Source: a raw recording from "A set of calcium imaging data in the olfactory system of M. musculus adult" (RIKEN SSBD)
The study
In vivo two-photon GCaMP imaging of the adult mouse olfactory system (sensory neurons, their axon terminals, and mitral/tufted cells), comparing activity during different nasal airflows and during odors at several dilutions.

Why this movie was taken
It is one trial of a series pairing guaiacol or acetophenone with periodic or continuous airflow, so that responses can be compared with and without sniff pulses. Here the labels indicate acetophenone 1:100 with continuous airflow; the odor itself may be pulsed. The signal is from mitral/tufted cells, inferred to be dendrites in glomeruli; the GCaMP variant is not recorded. Both panels show the same 509 x 24 µm strip, 0.66 µm per pixel. Top: fluorescence in gray, fixed contrast, lightly smoothed. Bottom: dF/F against the mean of 47-52 s, 4 µm blur: black no change, red +30%, yellow +80%, white +150% or more, blue -25%, cyan -50%. The 207 frames are 0.106 s apart, each the mean of 3 scans, covering 47.0-68.8 s of a 76 s recording. Stimulus times are not recorded; odor onset near 54 s is inferred from other sampled trials, and offset is unknown. No motion or bleaching correction; detector offset not subtracted.

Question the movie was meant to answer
Does fluorescence along the strip change around the presumed odor time under continuous airflow, and if so where, in which direction and for how long?

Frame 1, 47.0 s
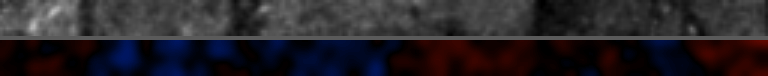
Mitral and tufted cells, the output neurons of the olfactory bulb, are resting in their pre-odor state, with calcium drifting only modestly around baseline. The strip probably crosses several glomeruli: granular GCaMP-filled neuropil, likely their tufted dendrites, is broken by dim gaps that may be periglomerular borders or blood vessels. In mice, each glomerulus collects axons from sensory neurons expressing one receptor type. Their glutamate depolarizes the tufts, calcium enters, and GCaMP brightens, while periglomerular and granule cells provide inhibition that can push calcium below its resting level.

Sniffing normally packages this input into pulses, and some sensory neurons also respond to airflow pressure. Continuous airflow removes the imposed pulses, so this trial asks which glomeruli acetophenone can excite or suppress without them, and whether their responses last or adapt.

At this moment neighboring stretches differ weakly in sign: a long stretch of neuropil left of center sits somewhat below its 47-52 s mean, while tissue just right of center and at the far right end sits slightly above it. Such regional grouping could reflect spontaneous, network or respiration-linked activity shared within glomeruli, but noise or slight tissue movement could produce it too, and one frame cannot separate them. No strong activation is present.

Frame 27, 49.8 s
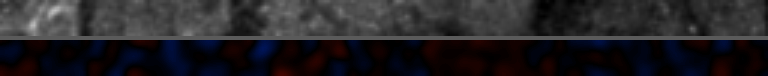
The mitral and tufted cells are still at rest, with no sustained excitation or suppression before the presumed odor time. Their weak calcium fluctuations do seem grouped, though. The neuropil between the dim gap left of center and mid-strip dips together near 48.0 s and is slightly raised by 48.8 s, while its right-hand neighbor is raised near 47.4 s, dips near 49.3 s and has almost recovered now. Each patch spans roughly 90 µm, about the size of a mouse glomerulus, and their border has no obvious dim gap, so activity may be separating two glomeruli that anatomy alone does not.

Dendrites in one glomerulus share sensory input, spilled-over glutamate and gap junctions, so spontaneous or breathing-linked drive could move them together. The differing signs argue against one uniform brightness change, but local tissue movement remains possible. The earlier "long stretch" below baseline probably covered two units, since its parts diverge by 48.0 s.

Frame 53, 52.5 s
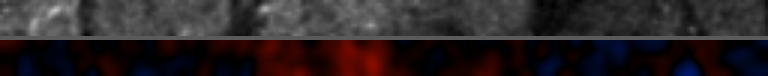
The mitral/tufted dendrites of one probable glomerulus, between the dim gap left of center and mid-strip, fluctuate together in weak, brief bursts. Calcium rises about 7-10% across roughly 85 µm at 50.2-50.6 s, returns by 50.8 s, dips about 8% near 52.2 s, then climbs within 0.3 s to about +8% now, locally near +14%. The right-hand neighbor stays near baseline both times, which strengthens the functional border proposed earlier. The tissue at the far right end keeps its own timing: up about 15% at 50.5-50.6 s, about 5% below its mean at 51.1-51.7 s.

Both bursts precede the presumed odor onset near 54 s and resemble each other, so they are probably spontaneous; an earlier odor arrival cannot be excluded for the second. They come at no regular interval, so nothing yet ties them to breathing. Shared excitation among sister dendrites, through glutamate spillover and gap junctions, could synchronize the tuft. Landmarks hold position, making sideways movement an unlikely cause, though a focal shift remains possible. Any odor response must exceed or outlast these bursts.

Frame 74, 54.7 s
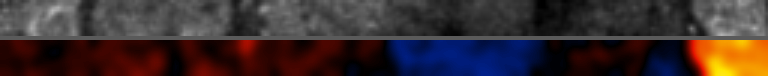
Mitral/tufted dendrites in one probable glomerulus, at the far right end, have just been strongly excited. Their calcium was at or slightly below baseline through 54.6 s, then GCaMP rises about 60% within one 0.1 s frame. The whole visible tuft, about 40 µm before the field cuts it off, lights up together and stops sharply at the dim border. This far exceeds the earlier bursts and fits the presumed odor time, so acetophenone probably reached sensory neurons whose receptor binds it, and their glutamate release depolarized this tuft without imposed sniff pulses. Neighboring landmarks stay put, arguing against sideways movement.

The glomerulus right of center drops together in the same frame, about 10% below baseline across some 90 µm. Inhibition recruited by the odor, through periglomerular, short-axon or granule cells, could do this. Dips of about 5% also came near 53.6 and 54.2 s, before the activation, so only persistence or recurrence would make suppression convincing. Tissue between the two stays near baseline. The left-of-center burster kept fluctuating before the odor, reaching about +13% at 53.5 s and +10% at 53.8 and 54.5 s, its largest resting bursts so far, which supports spontaneous activity.

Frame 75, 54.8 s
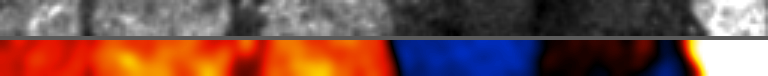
Mitral/tufted dendrites in several more glomeruli have now been recruited, all within about 0.1 s. The left half, raised by only 4-10% at 54.7 s, reaches roughly +30% at its far end and +45-50% in the burster and its left neighbor, while the far-right tuft passes +150%, where the scale clips its true size. Excitation did not spread across the bulb from that tuft, because the two stretches between stay near or below baseline. More likely, separate sensory channels were driven almost together, the far-right one slightly earlier or more steeply, perhaps through higher receptor sensitivity. At 1:100, acetophenone could plausibly engage many receptor types.

The burster now far exceeds its earlier bursts and stops abruptly at its mid-strip border, strongly supporting a functional boundary there. The dim gap to its left brightens less, as expected for sparse tuft dendrites.

The right-of-center glomerulus deepens to about 15% below baseline, a dip that stray light from bright neighbors could not cause. Lateral inhibition is plausible, but its duration remains to be seen.

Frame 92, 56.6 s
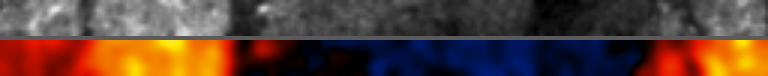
The excited glomeruli respond in shared surges about 0.6 s apart while holding their calcium for different times. The far-left tuft peaks at 55.0, 55.7 and 56.2 s (+85, +65, +54%). The burster's left neighbor peaks slightly before it, at +97, +100 and +83%, and still holds about +60% now. The far-right tuft passes +150% twice, reaches +144% at 56.2 s and falls to about +60%. The burster peaks near +88% at 55.0-55.2 s, falls to +10% by 55.6 s, rebounds to +49% at 55.8 s, manages only +14% at 56.3 s and is now at baseline, so its mitral/tufted response fades fastest. Channel-specific receptor adaptation or feedback inhibition could produce such different decays.

The rhythm was absent before the odor, and in a repeat trial the surges fall within about 0.1 s of these times. Free breathing would not repeat so exactly, so the odor was probably delivered in pulses.

A narrow patch beside the far-right tuft is recruited slowly, from near baseline at 55.0 s to about +30% by 55.9-56.4 s.

Right of center, calcium dips at 54.9, 55.6 and 56.2 s (-17, -12, -12%) and overshoots to +7-10% between dips, so its suppression is phasic, deepest as the left neighbor peaks.

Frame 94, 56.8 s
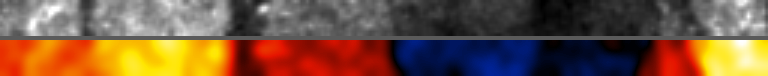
The excited mitral/tufted tufts surge a fourth time, about 0.6 s after the last, so their odor response keeps following the same rhythm rather than simply decaying. GCaMP in the burster's left neighbor climbs from about +60% to +79% at 56.7 s and levels off, while the far-left and far-right tufts keep rising, to about +46% and +105%. Another odor pulse reaching these glomeruli under the continuous airflow is the simplest explanation.

The burster joins later: still about 3% below baseline at 56.7 s, it jumps to about +22% across its whole width within one frame. It also trailed its left neighbor by 0.1-0.2 s in the earlier surges, and this rise already exceeds its pre-odor bursts of up to 13%. It therefore probably answers the same odor drive with a delay rather than bursting on its own. Its earlier fall to baseline was not lasting silence, so receptor adaptation alone explains it less well; phasic feedback inhibition is plausible.

The right-of-center glomerulus dips again, to about -13% at 56.7 s as the left neighbor peaks, and is already lifting to -9%. The repeated timing favors phasic inhibition recruited with each surge.

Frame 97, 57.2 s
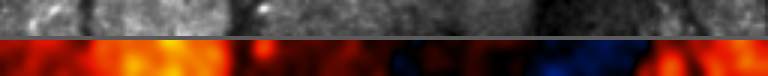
The surge breaks up glomerulus by glomerulus, in the same order as before. The burster's mitral/tufted dendrites peak near +35% at 56.9 s, about 0.2 s after the left neighbor, and are back to about +9% by 57.2 s. This is nearly three times their largest resting burst and falls on the shared 0.6 s rhythm, so it is probably odor-driven. A compact spot about 10 µm across at its left margin jumps to about +87% at the same moment and decays more slowly, to about +38%. It may be the soma of an external tufted cell, though a thick dendrite is possible. Because spot and tuft peak together, they probably share input.

The left neighbor dips to about +36% at 57.0-57.1 s, then rebounds to +52%, while the far-left and far-right tufts keep falling to +20% and +39%. Its earlier rebound suggests a shorter delay or faster local control in this channel.

Right of center, suppression lifts within one frame, overshoots to +11% at 57.1 s and returns near baseline, so it is phasic and not tied to the far-right tuft, which was still near +84% at the release. The dim stretch beyond it lies only about 4-7% below baseline, a slow decline since about 55.2 s.

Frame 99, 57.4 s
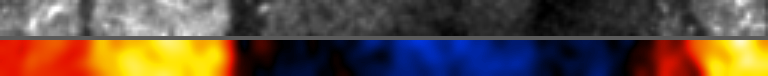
The odor-excited mitral/tufted tufts enter a fifth surge and keep the earlier rhythm. The burster's left neighbor leads, rebounding since 57.1 s from +36% to +77%. The far-right tuft follows from 57.2 s, reaching +84% and still rising, and the far-left tuft climbs from +19% at 57.3 s to +36%. The left neighbor's lead of roughly 0.1 s recurs from surge to surge, as a shorter delay from odor arrival to spiking in that sensory channel would produce. In other mice, mitral/tufted glomeruli follow fluctuating odor concentration, best in the strongest responders [PMC8127944], so pulsed odor could account for this rhythm without sniffing.

The right-of-center glomerulus reverses with them, falling from near baseline to about -9% at 57.3 s and -14% now. Its fall accompanies the left neighbor's rise and is deepest at that neighbor's peak, so the two may share a drive that excites one and inhibits the other, though their order cannot show which cell type carries the inhibition. Without any such rhythm before the odor, breathing movement is an unlikely cause.

The burster stays out so far, slipping about 3% below baseline, and its presumed external tufted cell has decayed to about +8%.

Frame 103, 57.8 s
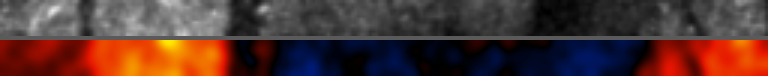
The surge collapses, and the suppressed glomerulus is released at almost the same time, so excitation and suppression follow one rhythm with opposite signs. Calcium in the burster's left neighbor halves from about +77% to +36% by 57.6 s, a fall fast enough to suggest that its mitral/tufted firing briefly slackened. The far-right tuft holds near +89% until 57.5 s, then drops to about +38%. The right-of-center glomerulus climbs from -14% to +8% by 57.7 s, then returns near baseline. Its earlier overshoot at 57.1 s gives the same 0.6 s cycle, favoring phasic inhibition. Breathing movement fits poorly, because this cycle was absent before the odor.

The glomeruli keep their order. The left neighbor already recovers to about +49% while the far-left tuft keeps falling to +15%. The late-recruited narrow patch peaks near +26% at 57.6 s, after its neighbors, and eases to +20%, so it follows the rhythm weakly and late. The dim stretch beside it remains about 6% below baseline. The presumed external tufted cell and the burster rise together at 57.6 s, to about +30% and +8%, a weak late echo of the surge.

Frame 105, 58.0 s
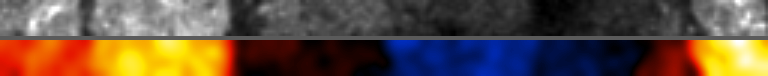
The odor-driven rhythm completes another cycle: mitral/tufted tufts surge again about 0.6 s after the 57.4 s surge, and the right-of-center glomerulus is suppressed again. The burster's left neighbor had already turned upward at 57.8 s and builds to about +73%. The far-right tuft starts a frame later but climbs more steeply, from +38% to +70% and +98%. The far-left tuft rises only in the last 0.1 s, to about +39%.

The suppressed glomerulus falls to about -11% by 57.9 s and -12% now, before the far-left tuft joins but together with the left neighbor's rise. This repeated order supports phasic inhibition recruited early in each cycle, perhaps through periglomerular or short-axon cells.

The narrow patch slips from about +25% to +15% as its far-right neighbor surges. It has peaked 0.2-0.3 s after the left neighbor in earlier surges, so its delay alone could explain this; lateral inhibition is possible but not needed. The burster rises from about -5% to +3%, too little to distinguish from its resting fluctuations.

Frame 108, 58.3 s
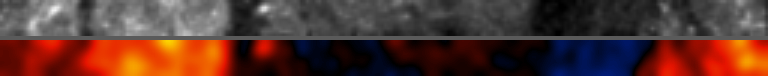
The surge breaks up again and the right-of-center glomerulus is released, so another cycle of the 0.6 s rhythm is complete. Calcium in the burster's left neighbor falls from about +73% to +34% by 58.2 s, then rebounds to +46%, while the far-left tuft keeps falling to about +17%. The far-right mitral/tufted dendrites stay near +93% through 58.1 s and only then drop, to about +41%. This tuft peaks about as late as the far-left one and roughly 0.1 s after the left neighbor, so its strength does not make it the earliest.

The suppressed glomerulus passes from -12% to about +7% by 58.2 s. Its dim neighbor instead remains about 7-8% below baseline, nearly steady. The two are therefore probably inhibited differently, one in phase with each pulse and one tonically; one field-wide brightness change could not do this.

The narrow patch recovers to about +25% at 58.2 s, as the far-right tuft falls, in keeping with its usual delay. The presumed external tufted cell rises to about +30% at 58.1 s and stays near there, its third rise at near 0.6 s spacing. The burster reaches +9% at the same time, a small rise in step with the spot.

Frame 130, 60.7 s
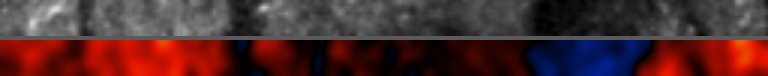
The odor-excited mitral/tufted tufts keep surging every 0.6 s, six seconds after activation, but each surge is weaker. The far-right tuft peaks at 58.6, 59.3, 59.9 and 60.4 s, at about +90, +78, +72 and +57%, with troughs near +25-45%. The far-left tuft peaks near +35% each time. The burster's left neighbor peaks just before them, from +65% down to +56%, with troughs of about +25-37%. That makes ten evenly spaced surges since 54.8 s, too regular and too tied to the odor period for free breathing. Successive peaks shrink fastest in the strongest tuft, as receptor adaptation or bulbar adaptation could produce.

The right-of-center glomerulus still dips with every surge (about -14, -16, -17 and -15%), deepest as the left neighbor peaks. Its overshoots have faded to about 0-3%, so on average it now sits about 7% below baseline: tonic suppression seems to have joined the phasic kind. The burster also sags by up to 10% between surges. The dim stretch stays about 6-9% below baseline throughout, the best candidate for sustained suppression; its low baseline signal with offset left in probably understates the true fall.

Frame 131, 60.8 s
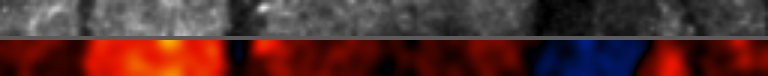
The excited glomeruli move in opposite directions: mitral/tufted dendrites of the burster's left neighbor gain calcium while the tufts at both ends lose it. The left neighbor rises across its whole width from about +24% to +36%, stopping at the dim gaps on either side, so its sensory drive or its release of stored excitation continues. This rise follows its last surge by the usual interval, but it is slower.

Over the same 0.1 s the far-left tuft drops from +16% to +9% and the far-right tuft from +27% to +12%, below its earlier troughs near +25-40%. A pause in sensory drive could do this, perhaps with local feedback inhibition. The fall is no faster than in earlier cycles, so GCaMP decay alone can carry it and no axial shift is needed. One uniform brightness change cannot explain the opposite signs.

The right-of-center glomerulus rises to about +8% and the burster to +11%, both released from their last dip; for the former this is its strongest rise since 57.7 s. The dim stretch stays near -7%, which strengthens the case for sustained suppression there.

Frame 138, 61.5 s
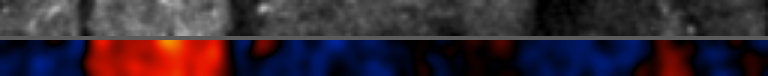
The mitral/tufted tufts at both ends have lost their odor excitation and slightly undershot their pre-odor calcium. The far-right tuft crosses baseline at 61.0 s, reaches about -9% by 61.2 s and recovers to -2%, while the far-left tuft settles near -6 to -8%. Their next surge, due near 61.0 s from the 0.6 s spacing, does not come, and the dips right of center stop with it. The odor train therefore probably ended about 60.5-60.9 s after ten pulses. A repeat trial loses its surges at the same time, although the valve times are unrecorded. Rebound inhibition or afterhyperpolarization could explain the undershoot.

The burster's left neighbor peaks near +45% at 60.9 s and still holds about +28%, so its drive or calcium outlasts theirs. The narrow patch does the same, peaking near +22% at 60.9 s and weakening to +9%.

The presumed external tufted cell climbs to about +49% at 61.2 s and falls to +12% by 61.5 s. The burster follows the same course at much lower amplitude, from about +8% to -7%, so the two share timing although the tuft hardly brightens. The dim stretch stays 4-8% below baseline, so its suppression, or a drift, outlasts the excitation at both ends.

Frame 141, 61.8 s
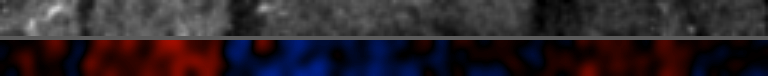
The last strongly excited glomerulus is losing its calcium while the suppressed dim stretch is released, so the odor response winds down from both directions. Mitral/tufted dendrites of the burster's left neighbor fall together from about +28% to +10%, with no rebound at the 0.6 s interval. With both end tufts already silent, odor removal is the likeliest cause, and the slower fall here suggests that odor or drive lingers longer in this sensory channel.

The dim stretch had declined slowly since about 55.2 s to 6-9% below baseline. It steps up through -1% at 61.6 s to about +4% at 61.7-61.8 s. This makes a purely steady drift unlikely and favors odor-linked suppression lasting about six seconds, probably inhibition from local interneurons. A repeat trial shows the same slow fall and abrupt release after the surges stop, which argues against a chance focal shift.

Both end tufts recover to near baseline without surging, so their undershoot was brief. The burster stays about 4-7% low, and the narrow patch weakens to about +6%.

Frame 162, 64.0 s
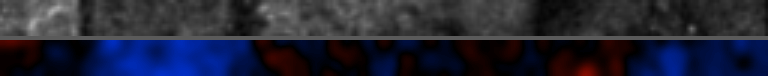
The left neighbor of the burster not only loses its odor excitation but becomes suppressed. Calcium in its mitral/tufted dendrites falls from about +10% through baseline by 62.2-62.6 s to about -14% at 63.7-64.0 s, together between the two dim gaps. The narrow patch also crosses below baseline and stays about 9-12% low from 62.9 s. These two units held excitation longest; their undershoot builds for over a second, unlike the brief one in the end tufts. Afterhyperpolarization, lingering interneuron inhibition or sensory drive falling below its resting level could explain this, most likely after odor removal. The same two units undershoot in repeat trials, and nearby tissue returns to baseline, so bleaching or chance axial drift is unlikely.

The presumed external tufted cell rises to about +18% at 62.2 s as the burster lifts from -11% to near baseline, and to about +20% at 63.3 s as the burster reaches +5%. Spot and tuft thus keep moving together, the tuft more weakly. The far-right tuft manages only one brief rise, near +10% at 62.6 s. The dim stretch dips again, to about -5% at 62.9-63.3 s, so its release is not yet complete.

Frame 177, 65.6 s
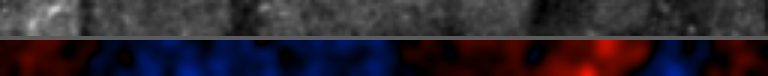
The dim stretch, suppressed while the odor tufts were excited, now swings the other way: calcium in its mitral/tufted dendrites climbs from near baseline at 64.4 s to about +5% by 64.6-65.1 s and +8-12% by 65.4-65.6 s, with patches above +20%. The rise stops sharply at the narrow patch, which stays about 6-9% low. Release from inhibition, rebound firing or a delayed off-response could cause it. A similar late rise in a repeat trial makes a chance axial shift less likely, and the low baseline signal with offset left in probably understates the true gain.

The burster's left neighbor is lowest, about -16%, at 64.5 s and then eases to about -11% by 65.4 s. A brief lift to -5% at 65.6 s is too short to call recovery.

The presumed external tufted cell jumps to about +27% at 64.6 s and decays by 65.0 s, and the burster moves with it by only 3-5%. Its activity therefore continues without clear odor drive. The burster then slips slightly below baseline as its right-hand neighbor rises to about +4%, showing their border again.

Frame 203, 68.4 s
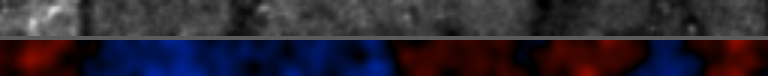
The mitral/tufted cells have returned to weak, locally timed activity, with no new odor-sized surge and no 0.6 s rhythm, but some glomeruli keep a shifted baseline. The burster's left neighbor stays about 7-12% low through 68.4 s, its brief lift at 65.6 s having reversed, and the narrow patch stays about 8% low. Both have now been low for about five seconds. The dim stretch stays about 4-14% above baseline, and the far-left tuft creeps up to about +5-11%. A repeat trial shows the same four shifts, so lasting inhibition in some glomeruli and release in others after the odor are more likely than chance axial drift; bleaching could not raise the latter two. How long they last remains open.

The far-right tuft wanders between about -6% and +10%, probably spontaneous drive. The burster produces its largest burst since the odor at 66.8 s, about +14% across its whole width, as the presumed external tufted cell reaches +27%. Both rise again at 67.9-68.0 s, to about +8% and +25%, and both fall below baseline by 68.4-68.5 s. Spot and tuft therefore share timing, through common input or coupling, and the tuft is recruited entire.

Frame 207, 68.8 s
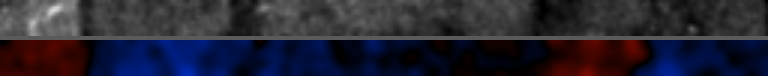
The mitral/tufted cells end the record in weak, locally timed activity, with no new odor-sized surge. The burster's dendrites, about 10% low at 68.5-68.6 s, recover to about -3 to -5% by 68.7 s, while the right-of-center glomerulus loses its slight rise of about 5%. Their opposite movements again mark two functional units, now both near baseline.

The far-right tuft falls from about +8% to -4% over 0.4 s as the far-left tuft stays near +7%. The two tufts surged together during the odor but not here, which fits a shared drive that came with the odor and has ended, though one fluctuation is thin evidence.

The burster's left neighbor and the narrow patch remain about 8-9% low, and the dim stretch about 7% high. Lasting inhibition and release after the odor are the likelier reading, because a repeat trial ends the same way.

Overall, continuous airflow did not prevent strong excitation: three glomerular stretches responded for roughly 6-7.5 s in ten surges 0.6 s apart, and the burster for about 2 s. Suppression was weaker, phasic right of center and sustained in the dim stretch; which inhibitory cells cause it remains unknown.

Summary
Mitral and tufted cells collect odor input through dendritic tufts in glomeruli, each normally fed by sensory neurons expressing one receptor type, while local interneurons shape the output. Before odor, the tufts fluctuated weakly, most in one probable glomerulus that burst by up to 13%. At 54.7 s the far-right tuft was strongly excited, and by 54.8 s the left half had joined, while tissue between them stayed near or below baseline. Parallel sensory channels were therefore probably driven, rather than excitation spreading.

The excited glomeruli then surged together ten times, every 0.6 s until 60.4 s, the burster's left neighbor leading the end tufts by about 0.1 s. The burster faded after four surges. The right-of-center glomerulus dipped with each surge, and the dim stretch sank slowly. Surges stopped together, the end tufts reaching baseline near 61 s and the left neighbor near 62.2 s, later falling to about -15%. The rhythm was absent before and after, and surges fall at nearly the same times in a repeat trial and with guaiacol, so the odor was probably pulsed. Adaptation and feedback inhibition could shape the different decays.

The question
Yes, for excitation. GCaMP rises abruptly at 54.7-54.8 s, far above the resting bursts: beyond +150% at the far right and to +85-100% across the left half by 55.1 s. Excitation lasts about 6 s in the end tufts, 7.5 s in the burster's left neighbor and about 2 s in the burster. Frames at 56.6, 58.0 and 61.5 s show these differences.

Suppression also occurs, smaller. The right-of-center glomerulus dips 12-17% at each surge and averages about -7% by 58-60 s. The dim stretch declines from about 55.2 s to 6-9% low, is released at 61.6 s and later rises; the uncorrected offset probably understates these changes. Both patterns repeat in a second continuous-airflow trial. In a periodic-airflow trial the right-of-center glomerulus already oscillates with airflow before odor and is suppressed more deeply, to about -19%, so airflow does shape its response. One trial per comparison and no odor times leave the cause open.

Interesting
1. The right-of-center glomerulus dips as its neighbors surge, although it is still before the odor. Each odor pulse may recruit phasic inhibition, or a pressure change at the valve may reach an airflow-sensitive channel. Confidence in the rhythm and its lock to the stimulus is high; in the mechanism, low. Record valve and pressure, give empty pulses, and block GABA receptors locally.

2. A compact spot at the burster's left margin flashes in step with its tuft (correlation about 0.8 before and after odor) but two to three times more strongly. It may be an external tufted cell. In slices such cells show little direct excitation from other tufted cells but strong periglomerular inhibition [PMC8664379], so common input may explain the match. Confidence is moderate for the shared timing, low for identity. Trace its morphology in a volume, then stimulate it singly.

3. After excitation, the left neighbor and narrow patch stayed about 8-15% low to 68.8 s, while the dim stretch rose about 8% and the far-left tuft about 7%. The same pattern in a repeat trial suggests a lasting, glomerulus-specific reset of activity. Confidence is moderate. Repeat with longer recordings, blank trials, known odor offset and volume imaging.

